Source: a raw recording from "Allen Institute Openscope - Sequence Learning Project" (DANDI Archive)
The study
Head-fixed mice on a running wheel passively watch three 2 s greyscale natural movie clips (A, B, C) while a multi-plane two-photon microscope images four visual cortical areas at two depths each. The authors ask whether cortical neurons come to predict a learned sequence, and whether this is common to several areas.

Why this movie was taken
It is one excerpt of many recordings, not chosen for its content. Awake male mouse 703100 (135 days old, Cux2-CreERT2;Camk2a-tTA;Ai93) is in a training session, with no earlier A-B-C training on record, 43 min in, at repeats 425-435 of 500. The plane is anteromedial visual cortex (AM), 176 µm deep. GCaMP6f in upper-layer excitatory neurons brightens when a cell fires. Left: fluorescence at fixed contrast. Right: dF/F against each pixel's median in this clip, 0% black to +100% white; flickering speckle is noise. Clips run back to back without grey; A starts at 0.9 s and every 6 s after, B and C 2 and 4 s later. The mouse runs throughout (3 s means 13-22 cm/s). The clip lasts 59.58 s (161 frames, about 0.37 s apart, each averaging 4 raw frames); pixels are 1.21 µm. It is motion-corrected, shrunk and smoothed, so brief events are blurred.

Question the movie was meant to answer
Which cells or processes in this field change in fluorescence, when, and is there any relation to the repeating clips?

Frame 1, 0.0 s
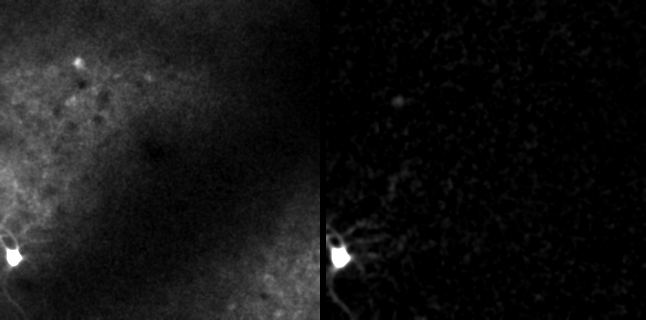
These are excitatory neurons of upper-layer AM, a higher visual area, seen through GCaMP6f. When a neuron spikes, calcium enters through voltage-gated channels, the sensor binds it and brightens, and the signal decays over hundreds of milliseconds as calcium is cleared, longer after a burst. Dim, mottled neuropil is the pooled signal of many fine dendrites and axons. The dark round gaps in it are probably quiet cell bodies or small vessels, and the broad dark band crossing the tissue is probably the shadow of a surface vessel. The experiment asks whether such cells lock to one clip of A-B-C or come to anticipate the next. Running also changes activity in mouse visual cortex, raising it on average in V1 but often lowering it in AM during visual stimulation (PMC8967903), so it is a rival explanation for any response.

Clip C is now in its last second. One neuron at the tissue edge is strongly active: its soma is at the top of the dF/F scale, so fluorescence has at least doubled over its median. Its dendrites and a long thin process are raised too, probably because spikes invade them. Its onset precedes the movie, so one frame cannot tie it to C. A small spot in the upper neuropil is slightly raised, while a brighter cell nearby shows no clear dF/F, so its brightness is near its usual level. Most of the field is quiet.

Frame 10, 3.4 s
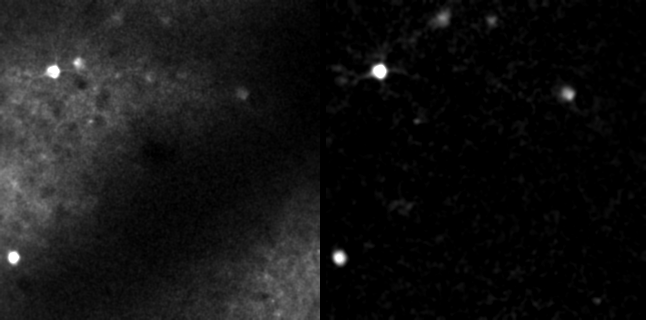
The active set changes from clip C into A and then B, while the edge neuron recovers from its burst. That neuron's dendrites and thin process dim by half at 0.4 s, brighten again at 0.7 s and fade from 1.1 s, so it probably fired once more late in C. Its soma is still bright at 3.4 s, though smaller in dF/F. Thin processes probably clear calcium faster because they have more membrane per volume; in layer 5 neurons of mouse V1, calcium signals also decay faster in dendrites than in somata (PMC6974354). The soma's slow decline suggests its strong firing has ended.

A small upper-neuropil cell is weakly raised at 0.7 s, just before A. Around A's onset (0.9 s), another cell in the upper neuropil and a dimmer one farther along, toward the dark tissue, switch on by 1.1 s, with a process at the opposite tissue edge. All three fade to near baseline by 2.2 s, consistent with brief bursts. A ring-shaped neuron near the dark tissue rises faintly at 1.9 s, 1.0 s into A. About 0.5 s into B, a different neuron beside the steadily bright cell fires strongly enough to raise its dendrites. The dimmer cell brightens again.

The dimmer cell may respond to clip changes rather than to one clip, but with one pass, chance or running remains possible.

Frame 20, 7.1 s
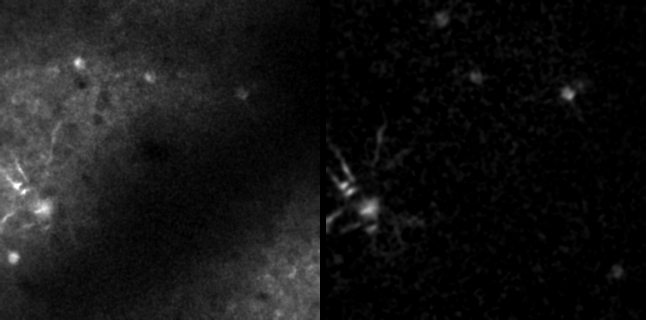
AM passes from a quiet stretch through C into a new large event around A's return. The neuron that fired hard in B is near baseline by 4.1 s, as after a brief burst, and rises weakly again 0.3 s into C. The edge neuron keeps declining, and is nearly at its usual level by 6.3 s.

At 6.7 s, as C ends, branches of a previously silent neuron near the edge neuron light faintly, one frame ahead of the cells of A's onset. By 7.1 s its soma is up about 60% and many branches are bright, some nearly as bright as the soma. Strong spiking that invades the dendrites is likely, though some branches may belong to a neighbour. The event seems to start before or right at A's onset, so A's content may not have driven it.

The small upper-neuropil cell that was raised at 0.7 s rises again at 6.7 s, the same late phase of C, a hint of late-C firing. At 7.1 s the other upper neuropil cell and the dimmer cell rise together again, as at the first A. The dimmer cell shows no rise just after C's onset, which weakens my clip-change idea and leaves A and B. Two passes cannot exclude running.

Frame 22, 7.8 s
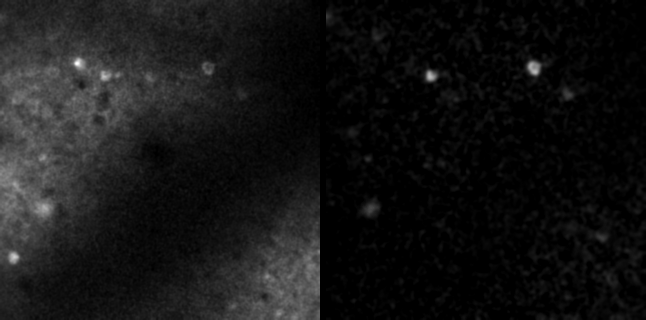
Early in A, activity in AM passes from one set of neurons to another. The neuron that lit its branches at 7.1 s has probably stopped strong firing: its branches are almost gone by 7.4 s, while its soma dims more slowly and is still raised at 7.8 s. Faster clearance in thin processes fits, as for the edge neuron. However, such a steep drop in one frame could also mean a very brief dendritic event, or branches moving out of focus.

The upper neuropil cell returns to baseline by 7.4 s and the dimmer cell fades, again like brief bursts near A's onset. The ring-shaped neuron near the dark tissue starts by 7.4 s and strengthens to about 55% by 7.8 s, at the same phase as its faint rise in the first A. Its ring shape fits GCaMP excluded from the nucleus. A cell beside the steadily bright neuron, on the other side from the one that fired in B, climbs in step with it, while a small spot next to it flashes only briefly.

The staggered onsets could follow changing content within A, but chance or running could also explain them.

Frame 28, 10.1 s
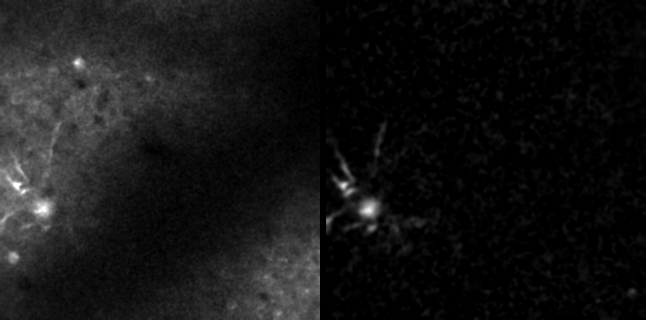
AM quietens late in A, then a few neurons fire briefly around B's onset (8.9 s), and the branched neuron bursts again about 1.2 s into B. The ring-shaped cell and the cell beside the steadily bright neuron are nearly back to baseline by 8.2 s, so both probably fired briefly. At 8.9 s one neuron in the left neuropil flashes strongly and is almost gone by 9.3 s, with fainter cells near the top. Frame averaging leaves it unclear whether late A or B's first image drove it. The dimmer cell rises weakly at 9.3 s, 0.4 s into B, near the phase of its rise in the first B.

The branched neuron's soma sinks to near baseline, then soma and many branches brighten together within one frame by 10.1 s. This fits spikes invading its dendrites, and weakens simple locking to A's onset, since its first burst came around C's end and A's first images. The cell that fired 0.5 s into the first B shows no matching response now, evidence against reliable B selectivity. Running or spontaneous bursting remain possible.

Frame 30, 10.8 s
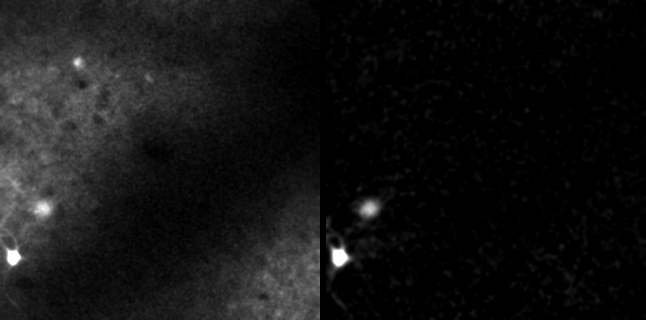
The edge neuron, nearly back to its usual level by 6.3 s, bursts again just as its branched neighbour winds down. Within one frame its soma goes from quiet to the top of the dF/F scale and its processes light up, as expected when a volley of spikes invades the dendrites. Its soma was already in focus beforehand, so movement alone is an unlikely cause. This falls at the B-to-C boundary (10.9 s), too close for frame averaging to separate late B, C's first image or anticipation of C. It was also active in the first C, but showed no burst in the second, so it does not follow every C.

The branched neuron's soma peaks at 10.4 s while its branches already dim, and by 10.8 s only the soma remains raised. The same order followed its first burst, favouring faster dendritic clearance over focus drift. A faint cell at the margin of the dark tissue rises only at 10.4 s; the ring-shaped neuron stays silent. Chance or running could still explain these bursts.

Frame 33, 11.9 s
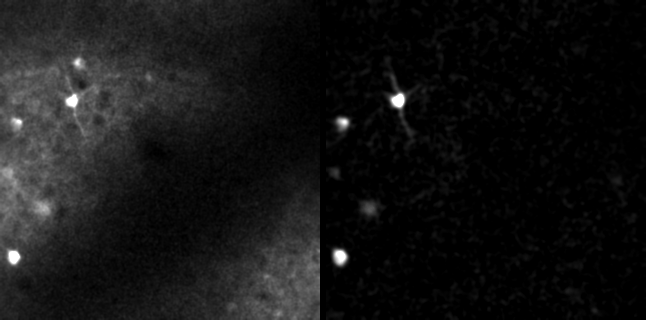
Within the first second of C, activity in AM passes to other neurons while two earlier bursts decay. The edge neuron's processes stay raised at 11.2 s and are gone by 11.5 s, but its soma is still at the top of the dF/F scale at 11.9 s, again consistent with faster clearance in thin processes. At about the same point in the first C its processes were still raised, so the two bursts probably began at different phases, which weakens locking to the B-C boundary. The branched neuron's soma simply keeps fading.

A faint cell within the dark tissue rises briefly at 11.2 s, 0.3 s into C, as it did at 5.2 s. A left-neuropil neuron, a neighbour of the one that flashed at 8.9 s, fires strongly by 11.5 s and is already declining at 11.9 s. Next, a neuron farther into the neuropil from the steadily bright cell bursts within one frame, lighting its dendrites, probably as spikes invade them. It is not the cell that fired in the first B. It is the small spot that was slightly raised at 0.0 s, 1.1 s into C, so this C neuron has now fired near the same phase of two Cs. Running or spontaneous bursting remain possible.

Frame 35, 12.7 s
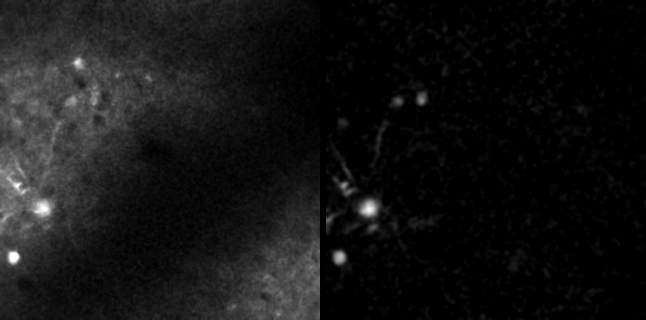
The branched neuron fires a third burst late in C. Its soma is still fading from the last burst at 12.3 s, then soma and branches brighten together by 12.7 s, again as expected when spikes invade the dendrites. A long thin process running toward the upper neuropil lights in the same frame, as in its two earlier bursts, and is probably one of its dendrites. The three bursts start around C's end (6.7 s), in mid-B and now about 1.8 s into C, roughly 3 s apart rather than 6 s, so no single clip drives them all. Two of the three start just before A's onset (12.9 s), which could reflect C's closing images or anticipation of A.

The C neuron loses its dendritic signal by 12.3 s and is only weakly raised at 12.7 s, so its burst was brief. The left-neuropil neuron and the edge neuron also decay, the edge neuron more slowly. The small neighbour of the C neuron, weakly raised at 0.7 and 6.7 s, rises at 12.7 s, for the third time about 1.8 s into C. Running or spontaneous bursting remain possible.

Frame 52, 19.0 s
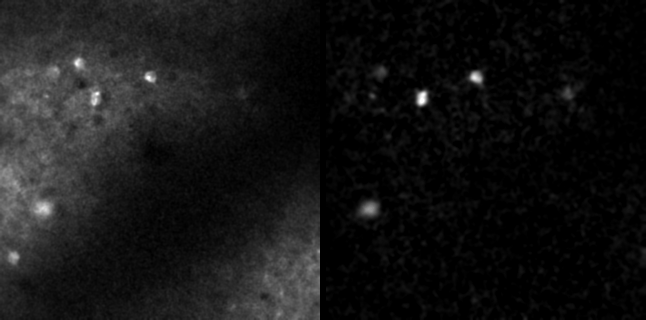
AM passes through a full A-B-C cycle and re-enters A, and several neurons fire at phases they used before. The ring-shaped neuron near the dark tissue is raised at 13.8 s, 0.9 s into A, as near that phase in both earlier As. Cells near the top rise at the A-to-B boundary (14.9 s), as fainter ones did at 8.9 s. The dimmer cell rises weakly near A's onset and again 0.7 s into B, so it has answered every A and B so far. The C neuron fires about 1 s into C (17.9 s), 6 s after its last burst. These repeats suggest clip-locked firing.

The branched neuron decays to baseline by 16.8 s, so its roughly 3 s spacing did not hold. It bursts again at 18.2-18.6 s, from 1.3 s into C, lighting soma and branches as when spikes invade them. By 19.0 s the branches are dark while the soma is still raised, as if thin processes had cleared first. The neighbour of the C neuron starts by 18.6 s and peaks at 19.0 s, so it has fired as C gives way to A in every cycle so far. The upper neuropil cell and, faintly, the dimmer cell then join at 19.0 s, as at A's three earlier onsets. Running remains possible.

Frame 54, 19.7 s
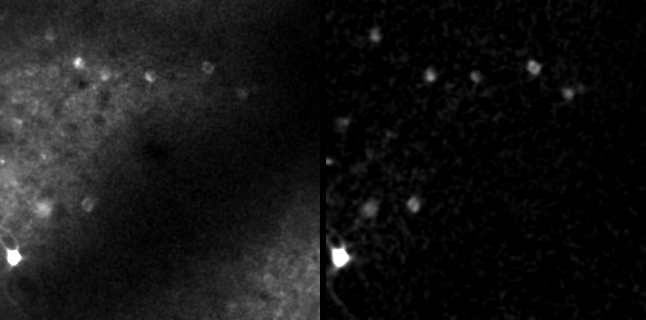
Early in A, AM hands activity from the cells of A's onset to a second group, while the edge neuron bursts again. By 19.4 s, 0.5 s into A, its soma lights as a ring, as expected with GCaMP excluded from the nucleus. By 19.7 s the soma is at the top of the dF/F scale and its processes are raised, probably because continued spiking invades them. Its earlier bursts were in C and at the B-to-C boundary, so this one argues against a fixed clip preference.

The late-C neighbour of the C neuron is nearly silent by 19.4 s, the upper neuropil cell fades by 19.7 s, and the dimmer cell peaks between. A straight process reaching the branched neuron's soma flashes at 19.4 s while that soma fades, so it may belong to another cell.

At 19.7 s two ring-shaped cells and the cell beside the steadily bright neuron are raised, with another near the top. One ring is the neuron near the dark tissue, which has now risen 0.8-1.0 s into all four As; the cell beside the steadily bright neuron has risen with it each time, though weakly in two. This strengthens clip-locking for both, though running isn't excluded.

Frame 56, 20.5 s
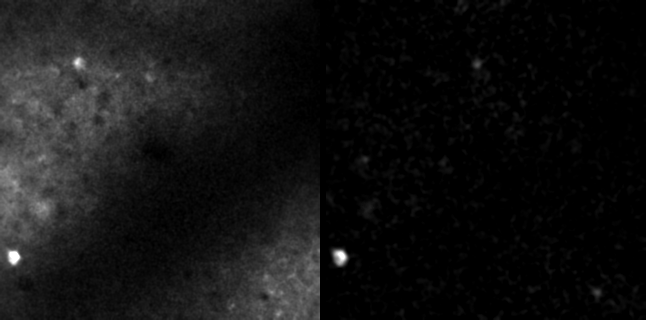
AM quietens late in A, as it did in the previous A seen in detail (by 8.2 s), which fits most of its active cells responding early in the clip. The two ring-shaped cells, the cell beside the steadily bright neuron and several fainter ones are all dimmer by 20.1 s and near baseline by 20.5 s, so their bursts were probably brief. This joint fall could reflect clip content, a shared change in state such as running, or partly a focus shift, although the ring nearest the edge neuron fades more slowly than the others.

The edge neuron has probably stopped strong firing. Its processes are gone by 20.1 s while its soma stays at the top of the dF/F scale, then drops below it by 20.5 s. The soma was still at the top a similar time after its 10.8 s burst, so this burst was probably weaker or shorter.

A small cell in the upper neuropil rises weakly only at 20.1 s.

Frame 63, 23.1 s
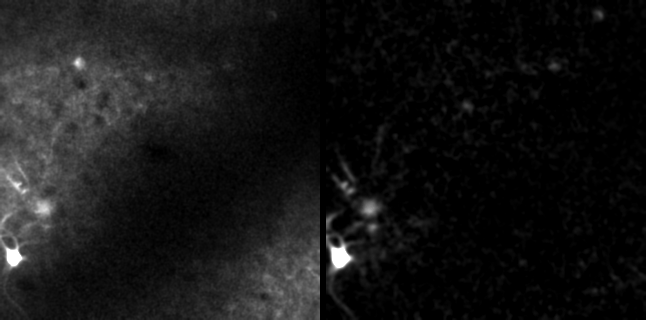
The edge neuron recovers from its A burst through most of B, then bursts again at the B-to-C boundary, and its neighbourhood follows. Its soma falls steadily to near baseline by 22.3 s, and by 22.7 s, just before C's onset (22.9 s), it is back at the top of the dF/F scale with nearby processes lit, as expected when spikes invade them. This nearly repeats the phase of its 10.8 s burst, two cycles later, which partly revives locking to the boundary. I noted no such burst in the cycle between, however, and frame averaging still cannot separate late B, C's first image or anticipation.

By 23.1 s a neighbouring soma, the branched neuron, rises with many more branches, so two cells fire together; some branches could belong to either. Shared input or running could drive both.

Early in B, the dimmer cell at the margin of the dark tissue rises by 21.2 s, strengthens to about 50% at 21.6 s and is gone by 22.3 s. It has now responded 0.4-0.7 s into all four Bs, as well as near A's onset, which favours content shared by the two clips or two separate inputs over a general response to clip changes.

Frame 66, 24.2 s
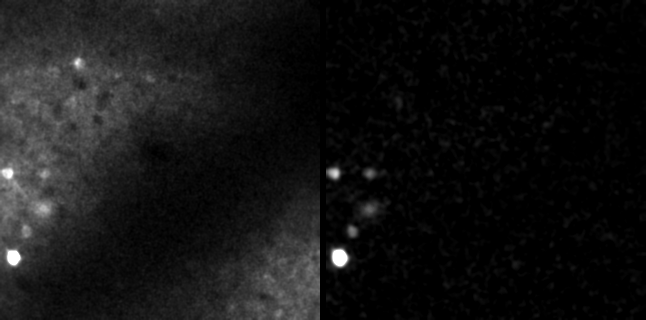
C begins with spike invasion of dendrites ending in two neurons, and by mid-clip other cells are firing. The branches around the edge neuron and the branched neuron have mostly faded by 23.5 s. The branched neuron's soma declines slowly to 24.2 s, while the edge soma stays at the top of the dF/F scale, which hides any early decay. As in earlier bursts, faster calcium clearance in thin processes fits, and strong firing has probably ended in at least the branched neuron.

Fine processes at the opposite tissue edge flash only at 23.5 s. At 23.8 s, 0.9 s into C, the C neuron lights briefly and is nearly gone by 24.2 s. It has now fired near the same phase of three consecutive Cs, and has shown no burst in A or B, which strengthens clip-locking.

A small cell between the edge and branched neurons strengthens from 23.8 to 24.2 s, when two more somata switch on. These staggered onsets could follow C's content; running or chance remains possible.

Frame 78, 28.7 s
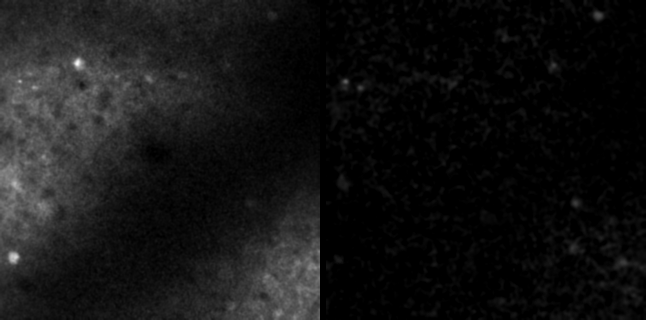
AM drops from mid-C bursting to sparse, brief firing through A and B, while the edge neuron recovers without another burst. Its soma is still at the top of the dF/F scale at 24.9 s, then falls steadily to near baseline by 28.7 s, as calcium clears after heavy firing. That frame matches the phase of its 22.7 s burst, just before C, and the neuron is silent, so reliable firing or anticipation before C now looks unlikely. A small neighbour at the tissue edge fires by 27.2 s and fades.

The branched neuron brightens slightly at 24.9 s without clear branches, suggesting some renewed spiking, then decays. The late-C neighbour of the C neuron fires at 24.6 s, 1.7 s into C, as in every cycle so far. Another upper-neuropil cell flashes at A's onset and again 0.3 s into B, so it is not exclusive to A. The dimmer cell rises weakly 0.4 s into A and 0.7 s into B.

At 25.7 s, 0.8 s into A, the ring-shaped cell near the dark tissue rises, a fifth consecutive A at nearly the same phase, though weaker, with the cell beside the steadily bright neuron and one near the top. Running remains possible.

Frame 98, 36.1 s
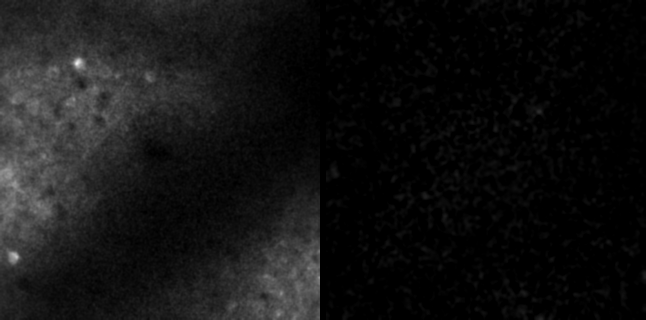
AM moves from firing in C, through a strong dendritic burst early in A, to near silence across the next B-to-C change. At 29.8 s, 0.9 s into C, the C neuron fires for the fourth consecutive C at the same phase and peaks at 30.2 s, strengthening clip-locking. The small cell between the edge and branched neurons fires with it, along with processes at the opposite tissue edge. The late-C neighbour fires around A's onset (30.9 s).

By 31.3 s, 0.4 s into A, the branched neuron lights soma and branches, faintly begun at 30.9 s, as when spikes invade dendrites. The ring neuron, the cell beside the steadily bright neuron and one near the top follow together at 31.7 s, the usual phase of A. At 32.4 s, with the branched soma almost at baseline, a straight process reaching it lights by itself, so that process may belong to another cell.

At 33.1-33.5 s, early in B, the neuron that burst in the first B fires again, and the dimmer cell joins at 33.5 s and peaks at 33.9 s. The edge neuron is again silent around C's onset (35.0 s), further weakening anticipation, and the C neuron barely responds in this C. Running remains possible.

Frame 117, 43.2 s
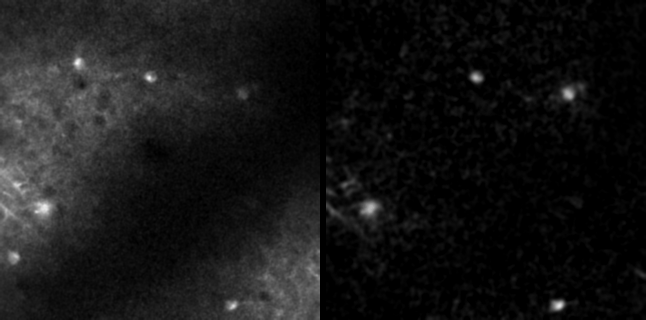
AM fires only sparsely through A, B and C, then several separated neurons fire around the next A's onset. In the first A, the second ring neuron, beside the branched neuron, fires at 37.6-38.0 s, while the first ring neuron and the cell beside the steadily bright neuron rise faintly at 37.6 s, 0.7 s into the clip. The C neuron is silent about 1 s into C (41.9 s).

The branched neuron's branches light faintly at 42.5 s, and by 42.8 s, still late in C, soma and branches are bright, as when spikes invade dendrites. They remain so at 43.2 s. This burst began before A (42.9 s), as its 12.7 and 18.2 s bursts did, so C's ending or anticipation fits better than A's images. At 43.2 s, 0.3 s into A, the upper neuropil cell and the dimmer cell brighten together again.

Yet at 37.2 s, the same phase of the previous A, the branched neuron was silent and the upper cell showed at most a trace, with a faint spot beside the dimmer cell. The change from C to A may therefore raise the chance of firing without reliably driving it.

A strongly active neuron in the opposite tissue had flashed weakly at 41.7 s, mid-C, and fires again at 43.2 s. The edge neuron shows no burst just after C's onset (41.0 s), the third such boundary in a row.

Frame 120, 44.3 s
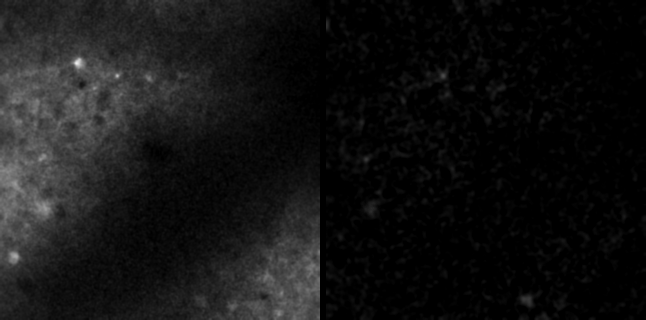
AM repeats a pattern seen in earlier A clips: the cells active at onset fade, a second group fires briefly, and the area is nearly quiet by 44.3 s, 1.4 s into A. The upper neuropil cell is almost back to baseline by 43.6 s and the dimmer cell follows by 43.9 s, as after brief bursts. The probable branched neuron loses its branches within one frame, while its soma fades to a trace by 44.3 s, much as after its 31.3 s burst. Strong firing has probably ended, with thin processes clearing calcium faster.

At 43.6 s the probable cell beside the steadily bright neuron rises, and a faint ring-shaped cell near the dark tissue appears, lasting to 43.9 s. If it is the earlier ring neuron, it has fired again 0.7-1.0 s into A, which supports locking to A's content, although its response is weak. Cells in the left neuropil and beside the branched neuron rise only at 43.9 s. Running could still contribute.

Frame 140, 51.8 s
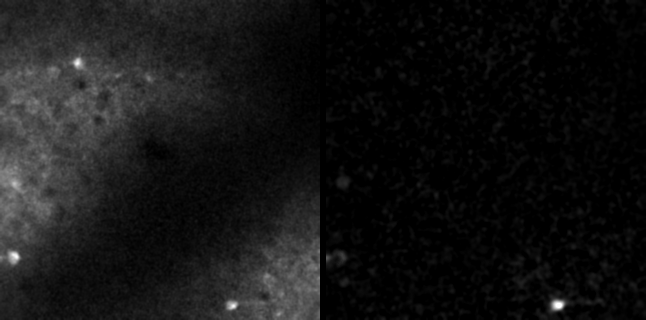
AM again goes quiet through B, then fires in C and more broadly across the C-to-A change. No cell stands out at 45.4 s, 0.5 s into B, so the dimmer cell's B response is unreliable. At 48.0 s, 1.1 s into C, the C neuron fires strongly with its dendrites faintly lit, probably by invading spikes, after two Cs with little or no response; it is near baseline by 48.8 s. Its late-C neighbour climbs from 48.4 s to a peak at 48.8 s, before A begins.

At 49.2 s, 0.3 s into A, three upper-neuropil somata are strongly raised together: that late-C cell, already fading; the neuron that burst in the first B, rising since 48.8 s; and the upper neuropil cell. The dimmer cell rises only weakly. The ring neuron and the cell beside the steadily bright neuron follow at 49.5-49.9 s, their usual phase.

The edge neuron bursts at 49.9 s, 1.0 s into A, after more than 20 s without a strong burst, reaching the top of the dF/F scale with its processes faintly lit. It falls to about 37% by 50.6 s, so it probably fired fewer spikes than in its earlier bursts. By 51.8 s, 0.9 s into B, a neuron in the opposite tissue fires strongly. Shared input could still synchronise the A group.

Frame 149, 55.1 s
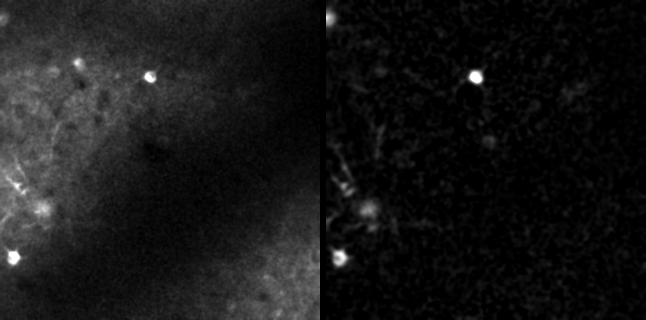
AM passes from sparse firing in B, through brief separate bursts in C, to a joint burst as C gives way to A. Around C's onset (52.9 s), a neuron at the margin of the dark tissue lights its soma and two long dendrites, as when spikes invade them. It is near baseline by 53.6 s, and frame averaging cannot say whether it began in late B. It has not burst before, so it shows no sign of clip-locking.

At 54.0 s, 1.1 s into C, the C neuron fires strongly and is fading by 54.4 s, its seventh C at about this phase, supporting clip-locking.

The edge neuron is already lit as a ring at 54.7 s, before A's onset (54.9 s), with faint branches around its neighbour. By 55.1 s, 0.2 s into A, it, the branched neuron with its branches, and the upper neuropil cell are active together. Most of the branched neuron's bursts have begun around this change (6.7, 12.7, 18.2, 30.9, 42.5 and now 54.7 s), from the last part of C to A's first images. Other cycles pass without one, so the change probably favours firing without guaranteeing it. Anticipation, C's closing images or shared input remain possible.

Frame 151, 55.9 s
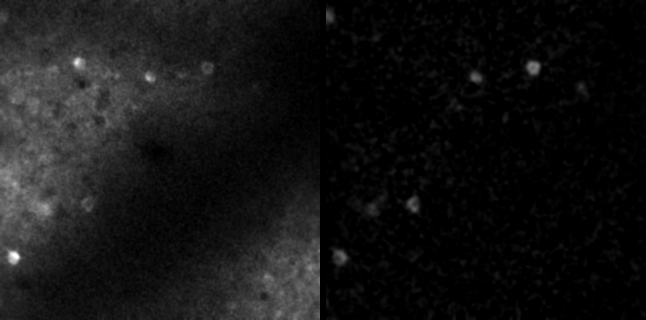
Early in A, AM again passes activity from its onset cells to a later group. The branched neuron has likely stopped strong firing: its branches are lost by 55.5 s, 0.6 s into A, and its soma sinks to a trace by 55.9 s, again as expected if thin processes clear calcium faster. The edge neuron's soma also dims steadily, much sooner than after its 10.8 s burst, so it probably fired fewer spikes this time. The upper-neuropil cell stays bright at 55.5 s and then falls sharply, as after a brief burst.

A neuron in the opposite tissue rises at 55.5 s. By 55.9 s, 1.0 s into A, two ring-shaped neurons switch on, the pair seen at 19.7 s. The one near the dark tissue has now risen 0.7-1.0 s into all ten As, though with peaks from about 16 to 56%, so it is reliably locked to A's content with variable strength. The one beside the branched neuron is clear in only a few As and weak or absent in the rest, so its response is unreliable. A change in running is an unlikely cause of so regular a response.

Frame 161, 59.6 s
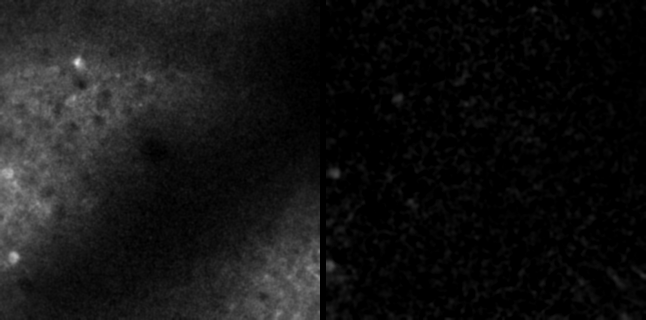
Firing in AM falls away late in A, then resumes with a separate burst in B and a cluster just before C. Both ring-shaped neurons are near baseline by 56.6 s, as after brief bursts. The dimmer cell at the margin of the dark tissue fires from 57.3 s, peaks at 57.7 s, 0.8 s into B, and decays slowly to 58.8 s. After three Bs with little or no response, its B response has returned at the usual phase.

The ring neuron beside the branched neuron rises again by 58.5 s and peaks at 58.8 s. A cell in the opposite tissue, one at the top of the dark tissue and a short upper process join it. This ring neuron therefore isn't exclusive to A. Frame averaging leaves late B, anticipation or C's first image possible, and shared input or running could drive the cluster.

By 59.6 s little remains. The movie ends before the usual phase of the C neuron. Across these cycles some neurons clearly keep a clip phase, but with one fixed order, a response to the current image and a learned expectation cannot be told apart.

